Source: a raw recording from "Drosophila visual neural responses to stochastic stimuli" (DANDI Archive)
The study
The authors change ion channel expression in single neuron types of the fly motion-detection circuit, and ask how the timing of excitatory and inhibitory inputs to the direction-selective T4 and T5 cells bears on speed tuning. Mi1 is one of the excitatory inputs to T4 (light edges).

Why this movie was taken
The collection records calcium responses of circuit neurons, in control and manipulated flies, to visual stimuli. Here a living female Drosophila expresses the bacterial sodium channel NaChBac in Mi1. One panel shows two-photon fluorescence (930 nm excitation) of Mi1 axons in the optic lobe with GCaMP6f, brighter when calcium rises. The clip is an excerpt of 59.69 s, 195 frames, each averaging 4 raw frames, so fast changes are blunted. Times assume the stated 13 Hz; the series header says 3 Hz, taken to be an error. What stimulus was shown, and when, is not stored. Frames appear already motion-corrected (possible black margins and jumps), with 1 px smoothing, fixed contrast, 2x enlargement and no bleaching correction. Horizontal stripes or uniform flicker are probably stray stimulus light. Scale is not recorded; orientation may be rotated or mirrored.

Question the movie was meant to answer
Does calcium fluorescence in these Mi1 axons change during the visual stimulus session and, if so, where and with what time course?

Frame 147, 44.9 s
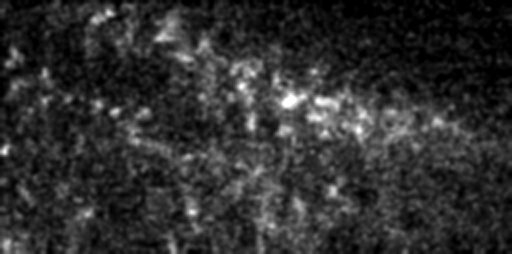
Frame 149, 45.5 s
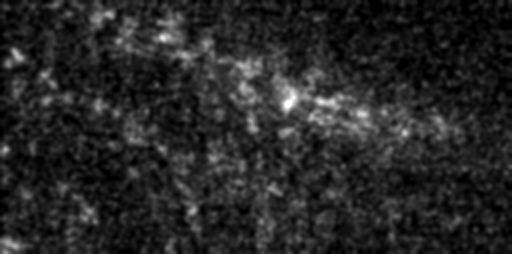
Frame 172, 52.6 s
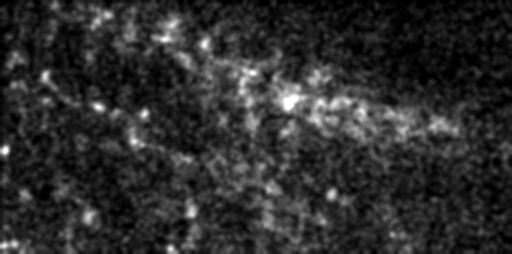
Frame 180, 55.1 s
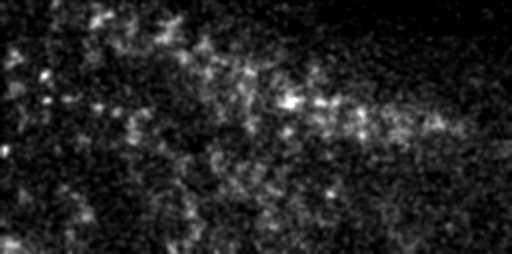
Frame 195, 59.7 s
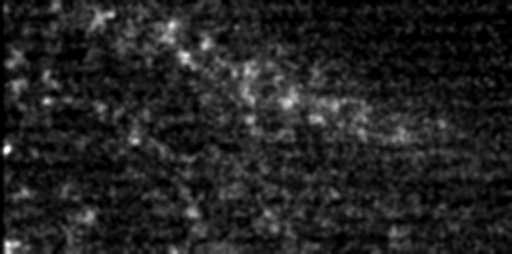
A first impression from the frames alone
Two neighbouring columns gain calcium signal as the tip falls at the end of the last bright period. Seen: between 55.1 and 56.0 s the tip and forked arbor fade, while the arbor just behind the brightest terminal becomes one of its strongest chains and the brightest terminal stays large. Stripes have returned, so the light is probably already steady. At 25.5 s the brightest terminal likewise peaks as the fluctuation ends. Established: GCaMP6f clearance alone can prolong a signal but cannot raise it. Inference: these columns receive new calcium entry after the changing light stops. It could be a response to the last step back to steady light, release from surround inhibition, or a regenerative NaChBac depolarization in some columns.

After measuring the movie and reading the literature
One column brightens after the flickering light stops
In one fly, a single small strip of nerve endings in the motion-vision circuit brightened for about a second after one of six bouts of changing light, while most neighbours dimmed; flies without the added sodium channel also show gains then, so it is most likely an ordinary response to the last change in light.

Mi1 carries light-increment signals to T4. The reader saw two neighbouring Mi1 columns gain calcium signal as the band's tip faded, and offered a last-step response, disinhibition or a NaChBac event. The stimulus log is missing and cycles cannot be averaged, so the cause is inferred.

Half of the observation holds, for one column at 1 of 6 stimulus ends. Stripes, marking steady gray light, return at frame 181. The chain behind the brightest terminal then rises from about 224 to 354 and stays above 300 for four frames, about 1.2 s, against a gray level of 199, SD 23. Three of 69 spots, all on this chain, stand out most once the population signal is removed. Registration made without that region leaves the rise in place. The tip falls from 198 to 104. The brightest terminal does not gain; its apparent growth is a displacement of about 1.5 px. The fork is near its noise. As a bare increase the chain's gain is matched at frame 40, within a stimulus period; what is odd is that its neighbours fell.

The light leaking into the image was low at frame 180 and back at gray at 181. The chain rises after 7 of 8 such steps in the movie, and after 6 of 7 without this one (p 0.017), while the tip rises after 4 of 8. A control fly with very probably the same sequence (stray light r 0.55, shifted maximum 0.23) gains across its field after this end, and at 3 of 6 ends in all. In a slowpoke fly, 7 and 10 of 47 spots double just after two successive ends while the rest falls. So such gains need no NaChBac.

The best reading is an ordinary local response to the last light step, at about 70%. Measurements against it: a light model fitted to earlier frames fails at the event, the chain follows light with negative sign at one frame's lag, and a similar end at frame 115 gave no gain. The steps are few and their threshold was set afterwards. A single NaChBac or spontaneous event remains possible (14%); the other testable NaChBac fly shows none.

Could the data handling have made it? Averaging four raw frames blurs onset to about 0.3 s and can merge dark and gray light in one frame, so step and dark responses cannot be told apart; it cannot create a four-frame rise in one chain. The excerpt gives only six ends. Motion correction and 1 px smoothing explain the brightest terminal. A small axial shift is not fully excluded.

The nearest paper opened shows Mi1 terminals rising at light onset. The source paper could not be opened.

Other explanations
1. NaChBac plateau or spontaneous event in one column, about 14%. For: once only, about 1.2 s, one column, poorly predicted by the light model; NaChBac plateaus over 100 ms are reported. Against: onset at the stripe return; regional gains at stimulus ends in the slowpoke fly, population gains in the control; chain rises after other light steps.
2. Release from surround inhibition, about 10%. For: chain rises as neighbours fall. Against: no specific evidence; needs stimulus geometry.
3. Motion or focus, about 5% for the chain; likely for the brightest terminal. For: 1.5 px shifts at 183-184, displacement pair. Against: chain gain survives registration made without that region; local correlation 0.83-0.90 against a mean of 0.87. A small axial shift cannot be fully excluded without a reference channel.
4. Photon noise, 1%. Against: four frames, three spots.
5. Slow GCaMP clearance: may hold up the brightest terminal; cannot raise the chain (established knowledge).

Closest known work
Nearest, PMC13211874 (opened, passages): Mi1 axon terminals with GCaMP6f rise transiently at full-field light onset and have a fast ON, slow OFF filter. Same: cell, part of cell, indicator, light steps. Differs: no NaChBac, no gain at the end of a noise period. Left as new: only that in one NaChBac fly one column rose at such an end while others fell.
PMC12487611 (opened, passages): NaChBac plateaus in other neurons, and lowered excitability in Kenyon cells; no visual stimulus.
PMC8371135 (opened, passages): noise and flash responses of T5 inputs, not Mi1 at stimulus end.
PMC5737883 (opened, passages): mentions a tonic light component in Mi1.
PMC12672718 (not opened, abstract only): simulated ON and OFF dynamics.

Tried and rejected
Similarity of change maps between ends: 0.49 for ends 82 and 180, but 0.66 for two others, so no sign of recurrence. Light-filter prediction: R2 0.34 for the chain, fails at the event. Regression without background subtraction keeps the negative one-frame sign (t -4.0 chain, -4.6 tip), so it is not a subtraction artefact. The control's gain in 44 of 53 spots is real but its other ends are mixed, so it is now reported as 3 of 6. Residual z alone rejected as a NaChBac test: the slowpoke fly reaches 12.7 and the control 5.4.

